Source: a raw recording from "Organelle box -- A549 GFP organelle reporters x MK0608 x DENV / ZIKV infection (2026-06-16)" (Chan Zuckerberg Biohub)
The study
Live A549 human lung adenocarcinoma cells carrying one GFP organelle marker and one mCherry virus reporter are filmed with or without dengue or Zika virus, and with MK-0608 (blocks viral genome replication) or its solvent DMSO. The collection allows organelles and reporters to be compared across these arms.

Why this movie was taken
It is one of 9 fields of the uninfected, DMSO control for the SEC61B set; fields may overlap and are not independent replicates. Top left: GFP-SEC61B (endoplasmic reticulum). Top right: label-free phase, one plane. Bottom left: mCherry pAL40, a dengue infection sensor. Bottom right: merge, GFP green, mCherry magenta. From general knowledge, not the record, such sensors are anchored in the endoplasmic reticulum and move into the nucleus when cut by viral protease. Spinning-disk confocal; 4 frames at 0, 6, 12 and 18 h after the first; 0.353 µm per pixel. No virus was added here. GFP is a maximum projection that may not span the whole cell depth; gamma 0.7, contrast fixed, bright parts can saturate; no bleaching, drift or focus correction. Cells can move, divide or detach unseen between frames.

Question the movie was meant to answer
Without virus or drug, how do the cells, the SEC61B signal and the sensor's distribution look over 18 h, and does anything change?

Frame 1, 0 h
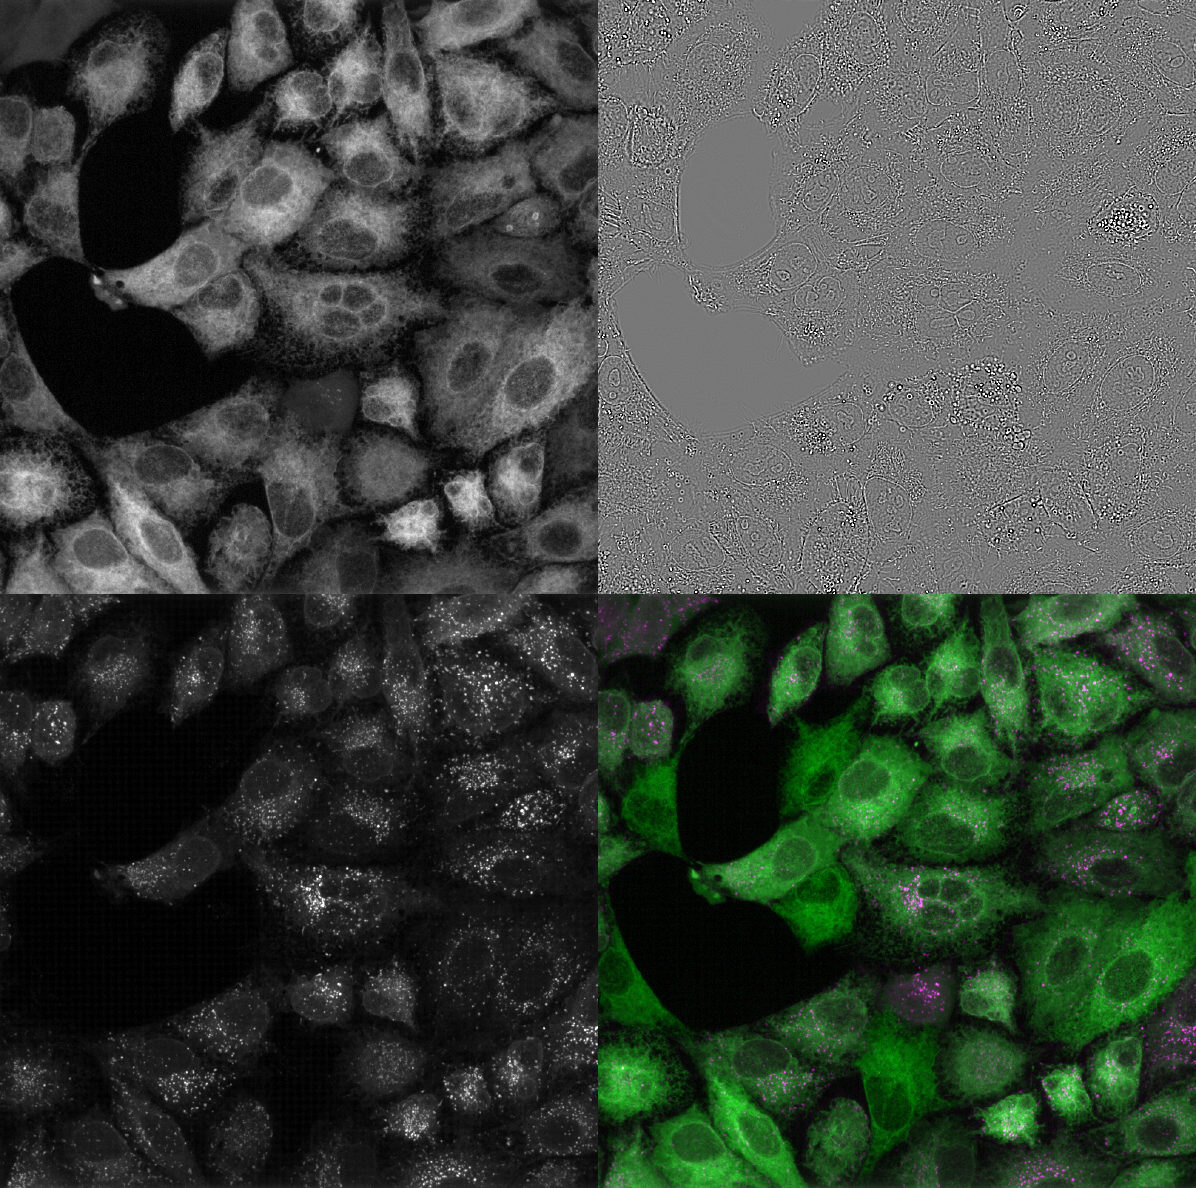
These A549 cells form a nearly confluent epithelial sheet, and their endoplasmic reticulum is marked by SEC61B, a small tail-anchored subunit of the channel that passes new proteins into the ER. Because the outer nuclear membrane is continuous with the ER, SEC61B outlines each nucleus, is dense around it and thins into a lacy network at the cell edge. Dengue and Zika remodel this same membrane to replicate, so this uninfected, DMSO arm shows what the ER and sensor do on their own.

At 0 h the cells are mostly well spread, with intact nuclear rims, around two smooth-edged cell-free gaps. One large cell has about four nuclei or nuclear lobes within one cytoplasm, probably from failed cytokinesis or abnormal mitosis, which is not unusual in a cancer line. A few cells are small and compact with bright ER.

The sensor lies in cytoplasmic puncta, often clustered beside the nucleus, over a faint diffuse signal, and no nucleus stands out as filled, as expected without viral protease. The puncta do not match the SEC61B network; they may be lysosomes holding acid-stable mCherry, or sensor aggregates. Expression is uneven: some cells beside the gaps have SEC61B but almost no sensor, and a few show the reverse, so each cell is best compared with itself.

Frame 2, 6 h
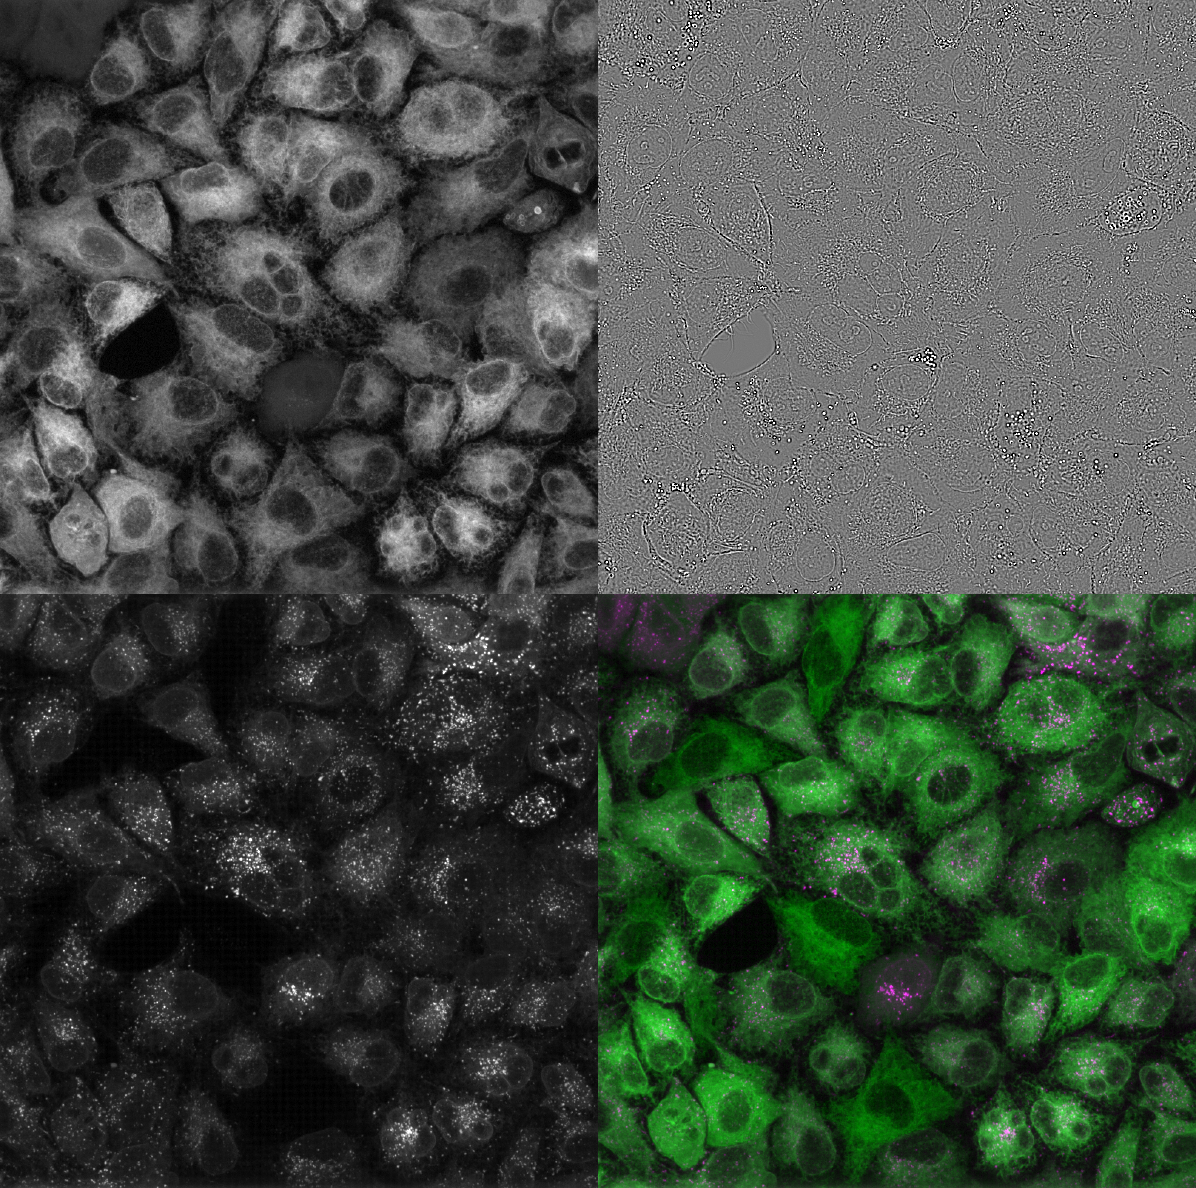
The sheet is closing its gaps: neighbouring cells have moved in, sealing the upper gap and leaving only a remnant of about 200 µm² of the lower one. The cell with about four nuclei has shifted roughly 25 µm toward the former gaps, while the compact cell with SEC61B-bright rings farther away has barely moved, so this is local migration rather than stage drift. Fine protrusions reach into the remnant, so crawling probably drives closure, perhaps with actin cables pulling along the smooth edges.

The field also holds more cells, about 64 against 49 by eye, so division probably adds to migration from outside the field. One smooth-outlined cell beside the compact one is probably in mitosis: its ER has lost its lacy edge and is excluded from two adjoining blocks where chromosomes would lie, split by a thin membrane. A two-lobed interphase nucleus is the alternative.

Other cells keep their nuclear rims and peripheral ER network while changing shape. The multinucleate cell retains its separate SEC61B-lined nuclei, and the small bright cells are now better spread, several with lobed or multiple nuclei, so irregular nuclei arise here without virus.

The sensor remains punctate and cytoplasmic, with no clear nuclear filling. Some cells filling the former gap carry SEC61B but almost no sensor, so a dark sensor area need not mean empty space.

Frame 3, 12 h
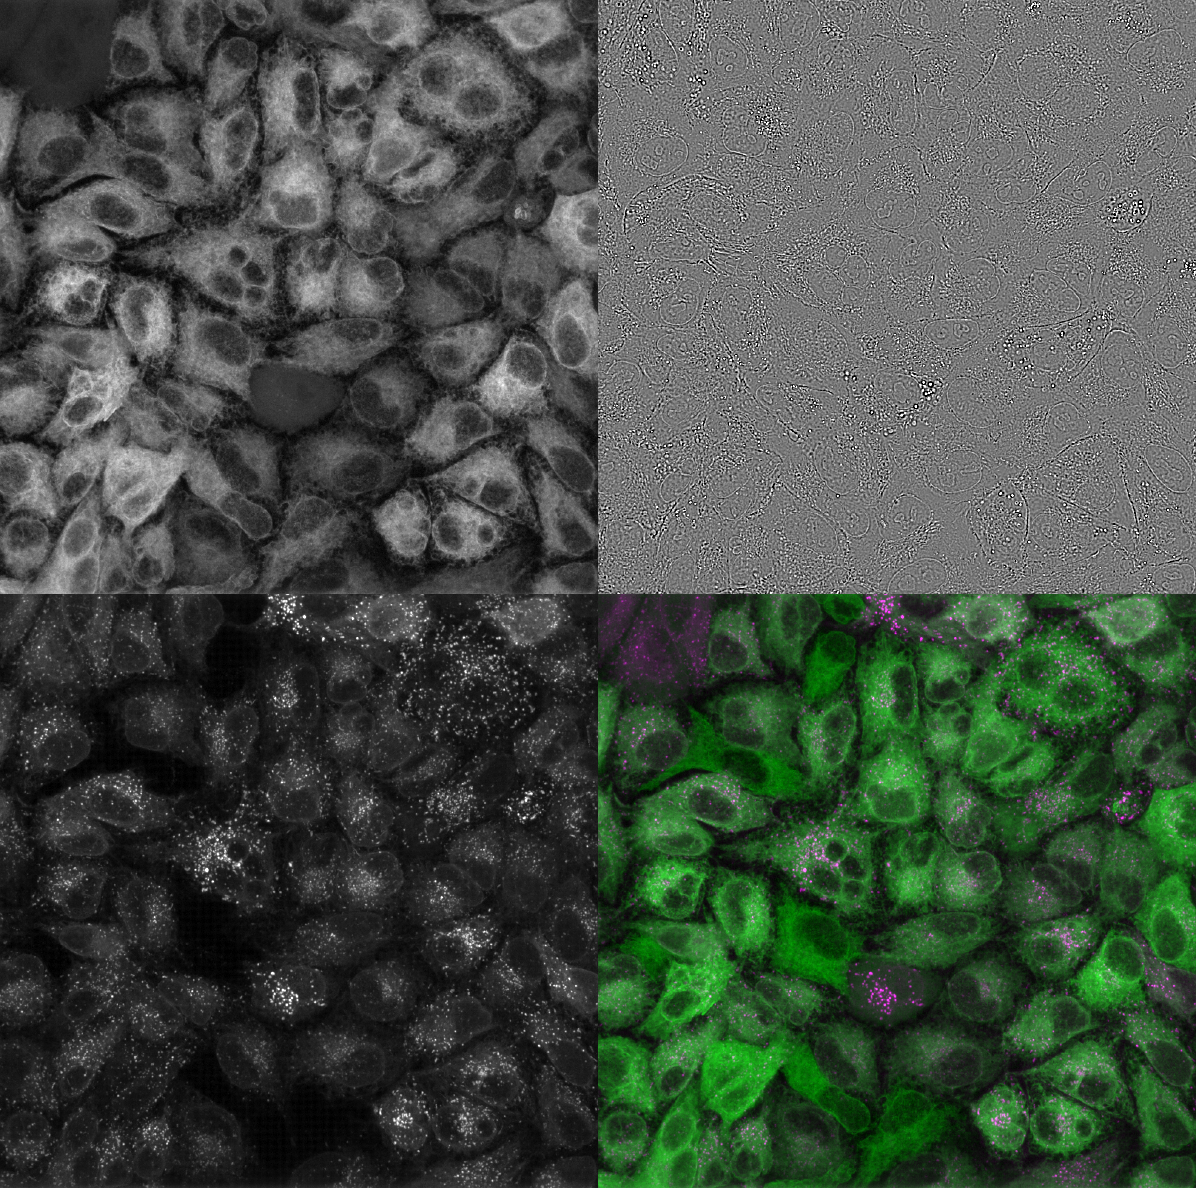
The sheet has now closed its last gap: SEC61B-bearing cells cover the remnant seen at 6 h, and the tissue looks nearly continuous. Neighbours have rearranged and the field holds about 72 cells by eye, up from about 64, so division and entry from outside the field are packing a sheet that has little free space left. Several adjacent cells of similar size could be daughters, but no dividing cell stands out at this moment.

The ER is not reorganised across the sheet: nuclear rims and lacy edges persist. The multinucleate cell keeps its separate nuclei while extending a tapered process, so its abnormal nuclear state has been stable for 12 h. A large binucleate cell, probably the oval cell there at 6 h, is more spread, with sensor puncta scattered toward its periphery.

The small cell with SEC61B-bright rings has shrunk and dimmed, its ER now patchy around the refractile vesicles it has held since 0 h and its sensor puncta clumped. It is probably dying, so occasional death needs no virus.

Elsewhere the sensor stays cytoplasmic and punctate, and no nucleus fills, giving no sign of protease-like cleavage. The cell with bright puncta but almost no SEC61B persists, so uneven expression is lasting; its puncta, tightly clustered beside the nucleus at 6 h, are now more numerous and more spread out.

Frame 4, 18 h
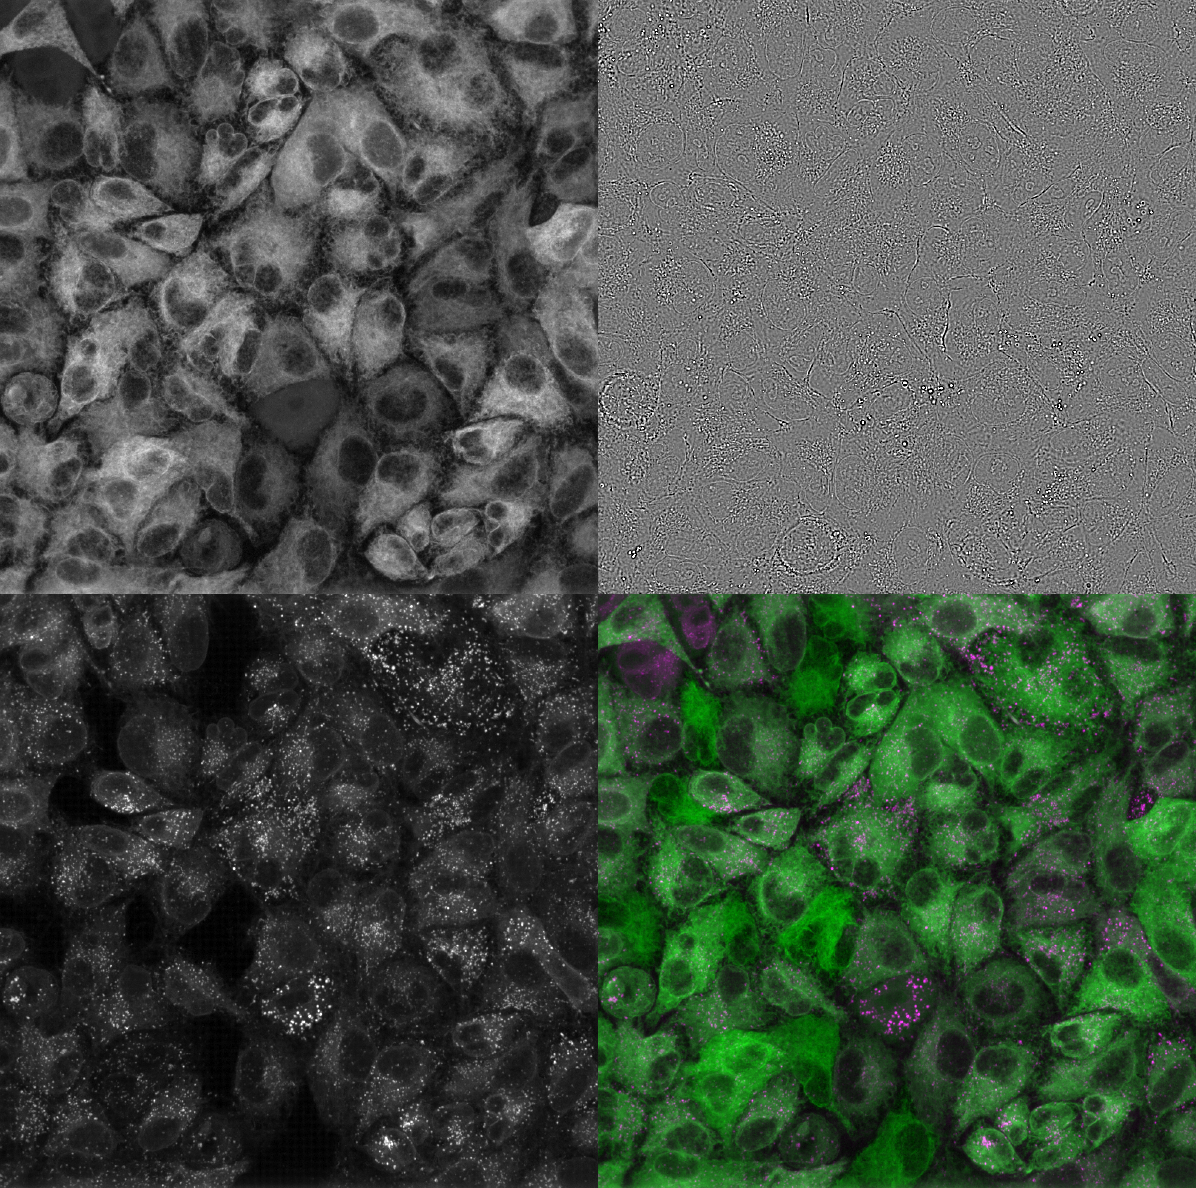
The closed sheet is packing more tightly as cells are added and rearrange: about 84 are now in the field by eye, against about 72 at 12 h and 49 at the start. Two cells have rounded up, each a smooth disc ringed in phase; they are probably entering or passing through mitosis, though chromosomes are unlabelled and rounding before death is possible. Small, bright neighbouring pairs may be recent daughters, so division probably accounts for much of the crowding.

The ER remains continuous with its nuclear rims and lacy edges, and the typical SEC61B level in cells is within about 5% of its 0 h value. Lobed and multiple nuclei persist, including a flower-shaped one. The cell with about four nuclei has probably drawn in its tapered process and become more compact, with fewer nuclei clearly separable in projection. The dying cell is probably the small angular remnant wedged between neighbours where it lay, now nearly without SEC61B but still holding refractile vesicles and bright sensor puncta.

The sensor stays cytoplasmic, and no nucleus clearly fills. Its diffuse signal has risen about a fifth since 0 h, which thicker, more crowded cells or slow accumulation could explain. In the SEC61B-poor cell the puncta have spread further, into larger spots around the nucleus, so puncta rearrange without virus. Over 18 h, the cells' positions, number and shapes changed far more than ER organisation or the sensor's compartment.

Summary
Uninfected A549 cells behave as a motile, multiplying epithelial sheet, and the ER they carry keeps its organisation while the cells move. At 0 h the sheet surrounded two smooth-edged gaps, together about 3,600 µm² or 8% of the field. Cells moved in, leaving one remnant of about 200 µm² by 6 h and none by 12 h. Cells in the field rose from about 49 to 64, 72 and 84 by eye, far more than the gaps could absorb, so the space per cell fell by about a third; a probable mitosis at 6 h and two rounded cells at 18 h suggest division supplied many of them, with some entry from outside. SEC61B kept marking nuclear rims, dense perinuclear ER and a lacy edge, at a typical level steady to about 5%. The sensor stayed mainly as cytoplasmic puncta, with a faint diffuse pool that outlines some nuclei, as expected if part of it sits in the ER; that pool brightened by about a fifth. Multinucleate and lobed-nucleus cells were present throughout; one with about four nuclei kept them separate to 12 h, then became compact and harder to resolve. One small cell, full of refractile vesicles from 0 h, had shrunk by 12 h and was probably a SEC61B-poor remnant with puncta at 18 h.

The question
Largely answered for this field. Without virus or drug, the sheet closed its gaps and became denser (0 to 18 h), but ER organisation did not visibly change, and no nucleus clearly filled with sensor in any frame. That absence is meaningful: in a dengue-infected field of the same set, some nuclei had filled by 6 h and most by 12 h, while SEC61B gathered into bright masses beside lobed nuclei. A similar ER-anchored reporter also enters the nucleus after viral cleavage (PMC9640912). Changes that infection readouts must discount include crowding, a slow rise in diffuse sensor (9 to 24% in three other uninfected fields), rounding, occasional probable death, irregular nuclei and rearranging puncta. The answer is limited because frames are 6 h apart, counts were made by eye, projection can hide fine ER structure or weak nuclear signal, and many cells carry little sensor. It cannot show what DMSO or MK-0608 does.

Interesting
1. Sensor puncta do not follow the SEC61B network, and in one SEC61B-poor cell they went from a tight cluster (6 h) through a looser one (12 h) to larger spots around the nucleus (18 h). They could be lysosomes, where mCherry stays fluorescent (PMC3931630), or aggregates. The change is clear, its identity is not. Test with LAMP1 or LysoTracker, and a bafilomycin block.

2. Cells with several or lobed nuclei survive for hours, including a flower-shaped nucleus at 18 h. Failed cytokinesis or faulty chromosome segregation could produce them; I am confident they exist, but not of their cause. Because nuclei also become lobed in the dengue field, shape alone is a poor infection readout. Image H2B every few minutes and compare parental A549 with the reporter lines.

3. The gaps had smooth, mostly inward-curving edges at 0 h, and the cells closed them within 12 h. In MDCK sheets such concave edges favour contractile actin cables and ER sheets, whereas convex edges favour lamellipodia and ER tubules (PMC12527913). Both may act here, with low to moderate confidence because actin is unlabelled. Image LifeAct with SEC61B at short intervals, and inhibit myosin or Arp2/3 separately, with proliferation blocked in a parallel arm.

